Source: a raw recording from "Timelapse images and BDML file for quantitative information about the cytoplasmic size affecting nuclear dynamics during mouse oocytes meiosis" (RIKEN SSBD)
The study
The authors followed live mouse oocytes with normal, experimentally halved or doubled cytoplasm through meiosis I by 3D confocal time-lapse, to test how cytoplasm size affects the acentrosomal spindle and chromosome alignment.

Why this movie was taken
It is one of a set used to track chromosomes and kinetochores when studying alignment. This oocyte's cytoplasm size is not recorded, and its caption mentions no knockout. Magenta: chromosomes (H2B-mCherry). Green: kinetochores (2mNeonGreen-CENP-C). The spindle is unlabelled and may be seen side-on, tilted or end-on. Single panel, 53 µm field around the chromosomes, smaller than the cell; 0.133 µm per pixel. There are 61 frames, 3 min apart as listed by the archive (0 to 180 min from the first frame shown). Time of nuclear envelope breakdown is not recorded, and only part of meiosis I may be covered. Each frame is a maximum projection of 29 planes 1 µm apart, lightly smoothed and shrunk, so depth is lost. Files numbered backwards in time (inferred) were reversed to play forward. Whole-field shifts may be microscope re-centring (inferred).

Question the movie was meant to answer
How do individual chromosomes and their kinetochores move and become positioned relative to one another over time during meiosis I?

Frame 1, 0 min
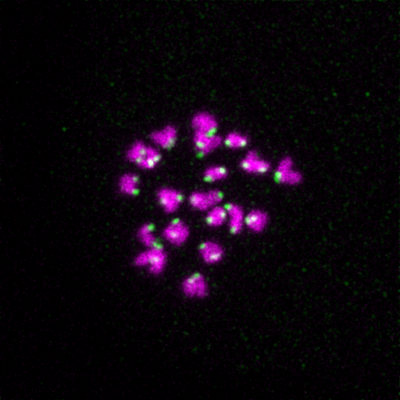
The mouse oocyte enters meiosis I with 20 bivalents, each a pair of homologous chromosomes held together by crossovers and arm cohesion. The two sister kinetochores of each homolog normally act as one unit, so a bivalent should show two main CENP-C sites that must attach to opposite poles. The oocyte lacks centrosomes, so microtubules organise around the chromosomes and only gradually form a bipolar spindle. In other work on these oocytes, bivalents first gather on the surface of the young spindle, then congress to its equator as attachments are repeatedly corrected. Tracking H2B and CENP-C together tests how each bivalent moves and orients, in a study asking how cytoplasm size affects that process.

Here the bivalents are condensed but unaligned, which fits early prometaphase. They lie mostly separate across a rounded area about 25 µm wide, with no plate; overlap in projection leaves fewer than 20 distinct bodies. Several central bivalents carry CENP-C at opposite ends, but their axes point in different directions, so they share no common spindle axis. Many peripheral bivalents hold their kinetochores toward the centre with their arms outward, probably because kinetochores engage central microtubules while arms are pushed away. The unlabelled spindle leaves that unproven.

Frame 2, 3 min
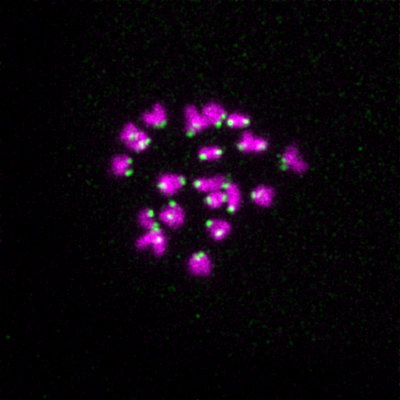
The bivalents are still unaligned, and their array is being rearranged rather than gathered into a plate. Setting aside a shift shared by all of them (probably re-centring or drift), bivalents on the two opposite flanks moved about 1 µm outward, widening the group by roughly 2 µm. The central bivalents mostly kept their neighbours. A growing microtubule mass pushing on chromosome arms could spread them this way, but a slight tilt of the whole array would look similar in projection.

Orientation is largely preserved. Most outer bivalents still hold CENP-C toward the interior, and two overlapping bivalents at the edge have slid side by side, so each now shows its kinetochores on its inner face. That persistence supports sustained engagement with central microtubules, though it does not prove attachment. Central bivalents turned only slightly, and the spacing between their paired CENP-C sites did not clearly increase, so there is no sign yet of stronger opposing pull or a shared axis.

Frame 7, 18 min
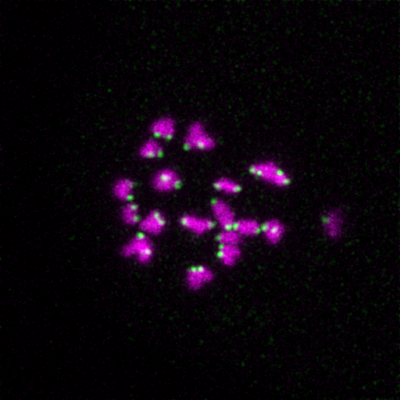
The bivalents are still in prometaphase, but several now behave as if pulled from opposite sides. One left of centre has drawn out and turned lengthwise, holding CENP-C at its two tips about 3.5 µm apart from 12 min on, versus about 3 µm at 3 min; rotation into the image plane could add to this. The small bivalent near the centre and the side-by-side pair on the flank lie roughly parallel to it, an early hint of a common axis. Another central bivalent lies steeply across that axis, so bipolar order is partial at best.

Position is sorted bivalent by bivalent. Of two overlapping bivalents on the flank, one moved inward by several µm while the other stayed peripheral, probably reflecting a new microtubule attachment. The lone outlier went about 5 µm farther out, its CENP-C still facing the group. It vanished at 9 min, returned, and is now dim, so it probably lies at the edge of the imaged depth rather than being lost.

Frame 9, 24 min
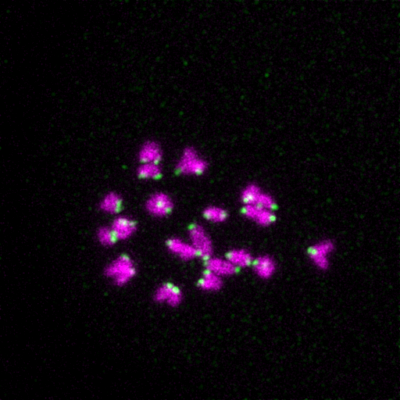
The spindle is still being organised, and more bivalents now look bi-oriented along a shared axis. In the lower central group, a bivalent that showed CENP-C mainly on one side has turned and drawn out lengthwise, with sites about 4 µm apart at its two ends. The side-by-side flank pair has separated into two parallel bivalents, each with CENP-C at both ends. These three, the bivalent left of centre and another central one lie within about 20° of each other, strengthening the hint of bipolar order, probably as microtubules sort into two poles. The steep central bivalent remains well off that axis.

Congression has not followed. Several left-flank and outer bivalents still hold both CENP-C sites on their inner faces, and one near the left flank moved 3–4 µm outward after subtracting the shared shift. Both sister kinetochore pairs may therefore still engage the same side. The outlier is bright again, V-shaped with CENP-C inward, supporting a depth effect; it has not rejoined the group.

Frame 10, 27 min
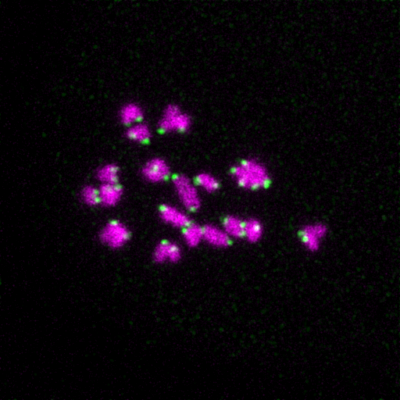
The central bivalents now behave more like parts of one bipolar structure. Four of those already sharing an axis turned the same way by about 10° or more in 3 min, staying roughly parallel, while the steep bivalent turned slightly the opposite way. Its angle from that axis fell from about 50° to 30–35°, and its CENP-C sites are nearly 5 µm apart, which supports opposing pull. Probably the young spindle is swinging or still settling its poles; the whole array did not simply rotate in-plane, because the outlier shifted in the matching sense but the upper and lower bivalents did not.

After subtracting a large shared shift (probably re-centring), the steep bivalent slid about 2 µm along its length and a lower central one moved about 2 µm inward. The upper group drifted outward 1–2 µm, CENP-C still facing inward, so congression remains uneven. The flank pair again overlaps in one mass with CENP-C around its rim, so its separation at 24 min was not lasting in this view.

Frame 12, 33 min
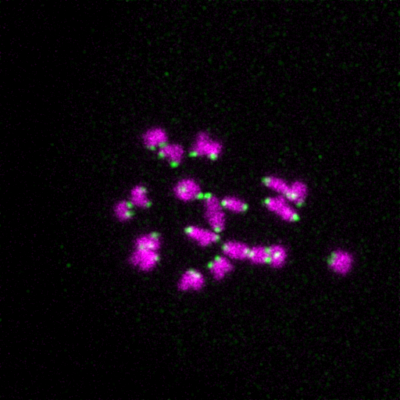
Bivalents are still bi-orienting, but the alignment of their axes is unstable, which fits a spindle that has not settled its poles. On the right flank, the crowded mass has opened into two parallel, drawn-out bivalents with CENP-C at their ends, about 4 and 4.5 µm apart, plus a rounder third body; the earlier "pair" therefore included at least three bivalents. Both lie within about 20° of the central group.

The convergence noted at 27 min did not last: two central bivalents swung back by about 14°, while the steep one turned farther away, to roughly 60° off their axis. Its sites remain nearly 5 µm apart, so it is probably still stretched, perhaps between microtubule bundles not yet merged into two poles.

Three lower bivalents lie in a row along the shared axis rather than side by side across it, so no plate is forming. One left-flank bivalent moved about 4 µm along the flank after 30 min, not inward; the outlier stays apart, CENP-C still facing the group.

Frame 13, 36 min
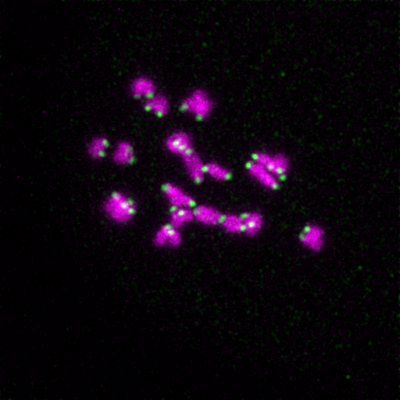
The whole bivalent array now turns almost as one body, while local sorting continues within it. Besides a shared displacement (probably re-centring), positions rotate about 7° in 3 min. The outlier follows the same arc, still presenting CENP-C to the group, so the oocyte or its central cytoplasm probably rotated; a spindle swinging with the outlier tethered to it would look similar. Unlike at 27 min, this turn involves nearly everything, so most changes in bivalent angle are not new bi-orientation.

After subtracting the rotation, the steep bivalent has swung back about 10° toward the common axis, though still about 45° off it. Its CENP-C sites appear nearer 4 than 5 µm apart, from relaxation or tilt. A lower bivalent moved about 2 µm inward beside the one left of centre, and two right-flank bivalents drew closer, still parallel. The row persists and an outer left bivalent moved out 1–2 µm, so no plate is forming.

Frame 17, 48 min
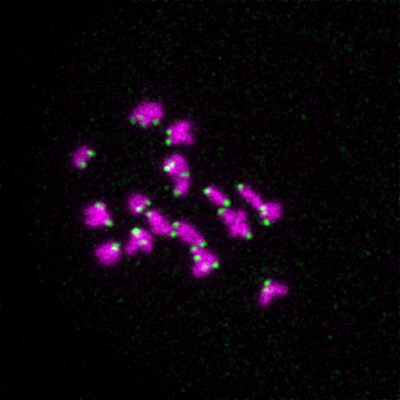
Congression is starting one bivalent at a time, while bi-oriented bivalents settle further onto a common axis. The inner left-flank bivalent travelled about 5 µm inward, mostly by 45 min, and now lies end-on to the bivalent left of centre with CENP-C facing it. This is probably microtubule-driven transport rather than stable bi-orientation. Gains can be lost: the lower bivalent that had moved in by 36 min slipped back 2–3 µm to overlap its outer neighbour.

The array turned another 10–15°, more slowly than before. Beyond that shared turn, the axes of five drawn-out bivalents narrowed from about 22° apart to 14°, supporting a maturing bipolar spindle. The steep bivalent does not conform: its CENP-C separation went from over 4 µm to 2.7, back to about 4.6, then 2.7 again as its angle swung, suggesting unstable attachments, though tilt contributes. The two parallel right-flank bivalents moved apart, the lower row persists and the outlier has not rejoined, so there is still no plate.

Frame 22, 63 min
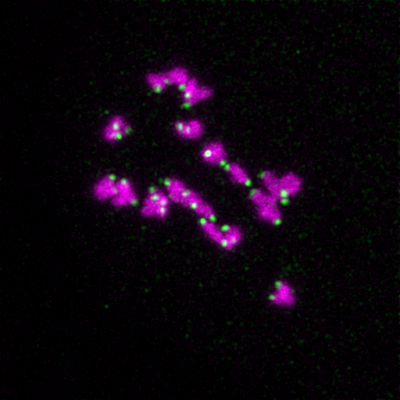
Bi-orientation is progressing, but congression is not. The drawn-out bivalents now form two rough files along the shared axis, one through the small central bivalent and one through the lower row. Most lie within about 20° of each other, with CENP-C at opposite ends, probably strung along microtubule bundles of a still-immature bipolar spindle; a plate would put them side by side across it.

The steep bivalent and its overlapping neighbour separated by 57 min. One now points along the axis, end-to-end with the small central bivalent; the other went 1–2 µm outward with CENP-C on one side, suggesting that correction reached only one. Their overlap hides which is which. The upper mass opened into two bivalents, still peripheral with CENP-C inward.

The two outer left-flank bivalents closed from about 5 to 2.6 µm apart. The inner one, which had congressed by 48 min, probably slipped back about 5 µm between 54 and 57 min: a second bivalent then appears beside the lone one at the left rim, and the count of 20 closes only if this is the same bivalent. Overlap around the bivalent left of centre leaves that uncertain. The array turned only another 5–10°, and the outlier remains apart.

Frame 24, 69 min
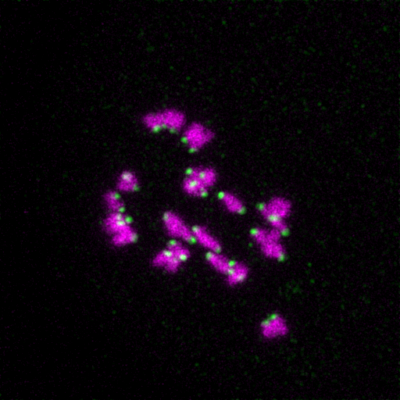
Congression resumes unevenly, with bivalents on the left and upper side of the group gathering inward. Between the opposite flanks the array narrowed by about 2.5 µm, nearly all by 66 min.

Relative to the small central bivalent, the neighbour that had been pushed outward returned about 3–4 µm. It now overlaps its former partner side by side across the shared axis, with four CENP-C sites between them. This broke up one end-to-end file and may mark a corrected attachment, but overlap obscures which sites pair. The mass at the left end of the lower row also slid about 3.5 µm along the axis to lie beside it. Both moves were fastest in the first 3 min, suggesting transport along existing microtubules.

Axes of the clearly drawn-out bivalents remain within roughly 10°, with CENP-C sites about 3.5–5 µm apart, supporting sustained bipolar pull. However, the lower row persists, the upper bivalents still face CENP-C inward, and the outlier remains separate, so there is no plate.

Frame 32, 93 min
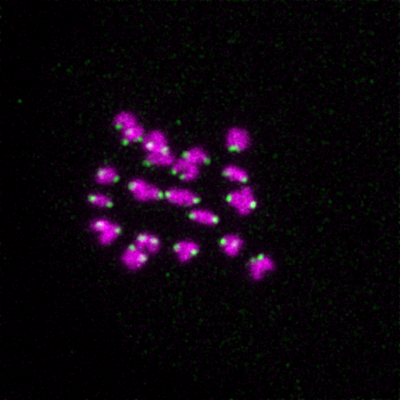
Peripheral bivalents are being brought into the array and more line up with its axis, but they are not congressing to one equator. The outlier moved from nearly 9 to about 5 µm from its nearest neighbour, reaching the group's edge with CENP-C still inward. The distance from it to the upper pair fell from about 32 to 26 µm, but unevenly: it rebounded at 81 min, then dipped to about 24 µm at 90 min. Such joint swings suggest the array tilted in depth, so only part of this need be microtubule-driven gathering.

The axes of the drawn-out bivalents turned in-plane by 25–30°, reversing briefly after 90 min, while bivalent positions turned only about 15–20°. They stayed roughly parallel, with CENP-C sites about 3–4 µm apart, supporting sustained bipolar pull whose direction may be shifting within the array.

Opened overlaps now reveal close to 20 bodies. The left flank resolves into bivalents lying side by side, CENP-C pairs roughly along the shared axis. One right-flank bivalent, freed by 78 min, instead holds both sites inward, suggesting it is not bi-oriented. With the outlier drawn in, bivalents span about 22 µm along the axis instead of about 28, but this is still longer than their spread across it, so there is no plate.

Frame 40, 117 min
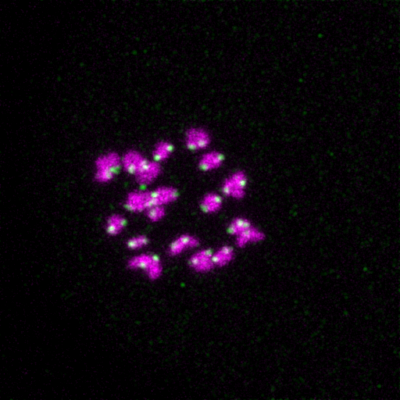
The bivalents are drawing into a more compact, rounded array, and the long-separated outlier has finally rejoined. It went from about 5 µm to 2 µm from its neighbour and now overlaps it, mostly by approaching before 102 min. Its CENP-C still faces inward with arms outward, so it was probably carried in by microtubules without yet bi-orienting. Bivalent centres now span about 16 µm along the shared axis, down from about 22.

The axes of drawn-out bivalents swung about 50°, mainly after 102 min, while bivalent positions turned only 20–35°. Between 108 and 114 min the mismatch was sharpest, so in-plane rotation of the whole array is insufficient; the spindle axis is probably still resettling. In other mouse oocytes the microtubule mass makes several attempts before a stable bipolar spindle forms (PMC7253481).

Most CENP-C pairs now look short. The small central bivalent's sites fell from about 3 to 2 µm apart, an outer one held near 2.5 µm, and bivalents surround a sparse centre. That combination would fit chromosomes on a belt around the spindle equator, an arrangement known from mouse oocytes (PMC12457643), seen partly along the spindle axis. Such tilt would foreshorten the pairs and exaggerate the axis swing; loss of tension is the alternative. Alignment along the spindle cannot be judged well from this angle.

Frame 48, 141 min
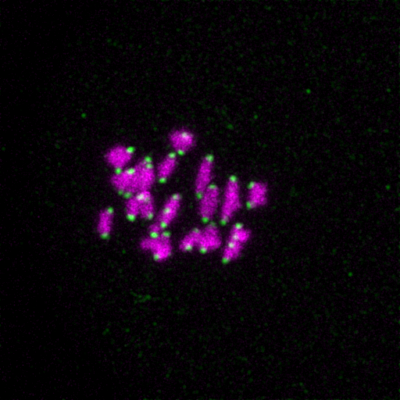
Opposing pull now appears to act on most bivalents along one axis, and the array has become flatter along that axis than across it. Three drawn-out right-hand bivalents turned about 45–50°, almost all by 129 min, then held that axis. Their CENP-C separations rose from about 2–2.5 to 4.5–6 µm, largely between 120 and 129 min and again after 132 min. The longest exceed earlier maxima, which favours increasing tension, probably through stronger kinetochore fibres. Because nearly all lengthened together, a spindle tilting into the image plane probably contributes; the short spacings at 117 min may then have reflected tilt more than relaxation.

Bivalent positions turned by only a few degrees, so whole-array rotation within the plane cannot explain this. Bivalent centres now span roughly 14 µm along the axis against 17 µm across it, where at 117 min both were about 16 µm. This is partial congression into a loose equatorial band, partly because the axis has swung across the array's longer side and partly because of tilt. It is not yet a tight plate.

The right-flank bivalent, probably the former outlier, now has its CENP-C pair along the axis with arms outward, consistent with bi-orientation at the spindle surface. Two of the three stretched bivalents closed from about 5.5 to 3.6 µm apart, sliding partly side by side.

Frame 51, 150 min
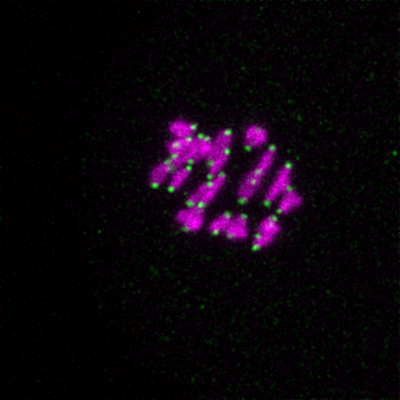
The bivalents keep their bipolar stretch and draw into a tighter equatorial band, though not a single plate. Their axes swung together by about 15°, swung back partway at 147 min, then turned again. Their positions followed broadly, by about 15°, so this time the spindle and chromosomes probably rock as one body. The three long right-hand bivalents keep CENP-C sites about 4.5–6 µm apart throughout, favouring sustained opposing pull over a brief tilt effect.

The two flank bivalents steadily approached each other, from about 20.5 to 18 µm. The left one came within about 2.7 µm of its neighbour, parallel to it, and the right one now overlaps the nearest stretched bivalent, suggesting gathering by microtubules. The central body also resolves into two parallel bivalents.

Bivalent centres now span about 13 µm along the axis, with less scatter along it than at 141 min, against about 16 µm across. Most therefore lie side by side, each with CENP-C at opposite ends. Two of the stretched bivalents lie nearly in line, still offset by about 3.6 µm along the axis, so individual bivalents remain off the equator and alignment is incomplete.

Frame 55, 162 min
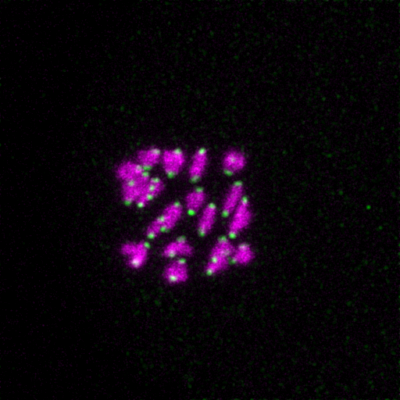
Most bivalents remain bi-oriented, and the array probably tips in depth, which makes its equatorial band look broader. CENP-C separations in the stretched bivalents fell together to about 4–5 µm, and over the array the typical spacing dropped by about a fifth. Meanwhile bivalent centres went from spanning about 13 to about 16 µm along the axis. A spindle axis leaving the image plane by roughly 30° would do both: it shortens each pair in projection and displaces bivalents at different depths along the axis.

The overlaps fit that reading, because bivalents that overlap must lie at different depths. Two upper central bivalents, side by side at 150 min, moved steadily apart until their centres were about 4.8 µm apart instead of 2, leaving them nearly end-to-end. The lower pair also went from side by side to stacked. Real sliding along parallel microtubule bundles, perhaps with some loss of tension, remains possible; the projection cannot separate it from tilt.

The in-line right-hand pair separated sideways by about 2 µm at 156 min, but their offset along the axis narrowed only briefly before returning to about 3.7 µm. The right-flank bivalent probably slid inward and down the axis to the lower group. Nearly every bivalent now shows its CENP-C pair along the common axis, including those at the rim, but there is still no tight plate.

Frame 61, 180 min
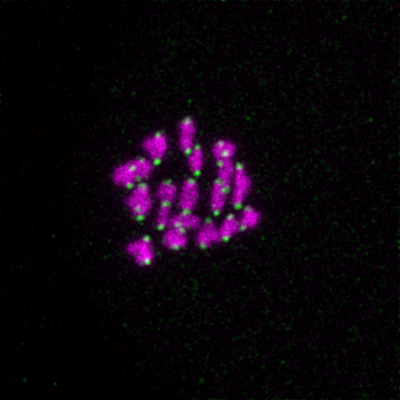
The array turns as one body while bivalents regroup inside it, and recording ends with alignment incomplete. Drawn-out bivalents swung about 25° by 174 min, then back about 10°. Positions turned broadly with them and most CENP-C separations held at about 3.5–5 µm, favouring sustained bipolar pull in a rocking spindle.

A bivalent left the left-flank mass by 171 min to lie parallel beside a central one. With others, it forms a loose side-by-side row across the axis. The overlapping lower-right bivalents opened into two, each with CENP-C at opposite ends. The upper-right rounded bivalent quickly closed from about 5 to 3 µm from its neighbour, by microtubule transport or by tilt.

The small central bivalent lies 3 µm or more outside this row, and bivalents still span about 16 µm along the axis, about as far as across it. Typical CENP-C spacing recovered after 168 min while this span hardly narrowed, so tilt alone does not fully account for it and some axial scatter is probably real. All bivalents remain unseparated. Nearly all now have CENP-C pairs along the common axis, so bi-orientation is close to complete before alignment is; later plate formation cannot be excluded.

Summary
This mouse oocyte's bivalents first became bi-oriented, then drew into a loose equatorial band, without reaching a tight plate. Without centrosomes, microtubules sort gradually into two poles, so each bivalent must find opposing attachments while the spindle axis is still forming.

At 0 min the bivalents were condensed and scattered, with mixed axes and many CENP-C pairs facing inward. From 18 to 33 min several lengthened along a rough common axis, but their alignment was unstable. By 63 min they formed end-to-end files, probably along microtubule bundles. Individual bivalents moved inward, and some slipped back.

The outlier reached the group's edge by 93 min and overlapped a neighbour by 117 min, when axes had swung about 50°. By 141 min most drawn-out bivalents shared one axis, with some CENP-C pairs 4.5–6 µm apart, suggesting opposing pull. Over the same period the array contracted along that axis: centres spanned about 22 µm at 93 min, 16 µm at 117 min and 13 µm at 150 min, when they spread wider across the axis (about 16 µm) than along it. By 162 min the band looked broader again while CENP-C pairs looked shorter, probably in large part because the spindle tilted in depth. At 180 min bivalents remained joined and spanned about 16 µm along the axis.

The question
The movie answers this partly. Bivalents move individually, in intermittent inward, outward and axial steps, while sharing rotations and probable spindle rocking. Their kinetochore pairs change from inward-facing or variously oriented (0 min) to mostly parallel and separated along one axis (141–180 min). The 33 and 63 min frames show that bi-orientation and equatorial position are separable, because stretched bivalents lie end-to-end. Later, from 117 to 150 min, both improve together. The outlier's return by 117 min shows late gathering.

Final alignment and anaphase are not covered. Projection hides depth and overlaps break identities, so true 3D tracks, inter-kinetochore distances and spindle tilt remain uncertain. A belt of chromosomes around a tilted spindle can look scattered along the axis, so projected span overstates misalignment. Without a microtubule label, attachments are inferred.

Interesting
1. *Stretch before centring.* At 33–63 min bivalents far from any equator stay extended. Opposing pull may therefore arise along local bundles before pole-to-pole forces balance. The early pattern is clear; the mechanism is a guess. Labelled microtubules and cold-stable fibre assays would test it.

2. *Arms outward, kinetochores along the axis.* At 180 min left-rim bivalents hold both CENP-C sites on their inner side, while central ones look like thin rods. They may all surround the spindle, the rods being seen face-on; differing crossover positions could also give these shapes, and in other mouse oocytes chromosomes in the inner region of the equator stretch earlier than outer ones (reported in PMC12457643). Moderately sure of the pattern, unsure of the cause. Unprojected stacks and crossover markers (MLH1 in fixed, earlier-stage oocytes) would help separate these.

3. *Axes turning more than positions.* Between 102 and 129 min axes swung roughly 80–90°, but positions only about 30°, so the array's long side ended up across the axis. Poles may be reorganising within the chromosome array, as expected if mouse oocytes make several attempts at a bipolar spindle (PMC7253481). Moderately sure, because CENP-C pairs looked short around 111–123 min, and an axis pointing partly toward the viewer exaggerates such swings. Image spindle-pole markers in 3D and compare halved, normal and doubled cytoplasm.

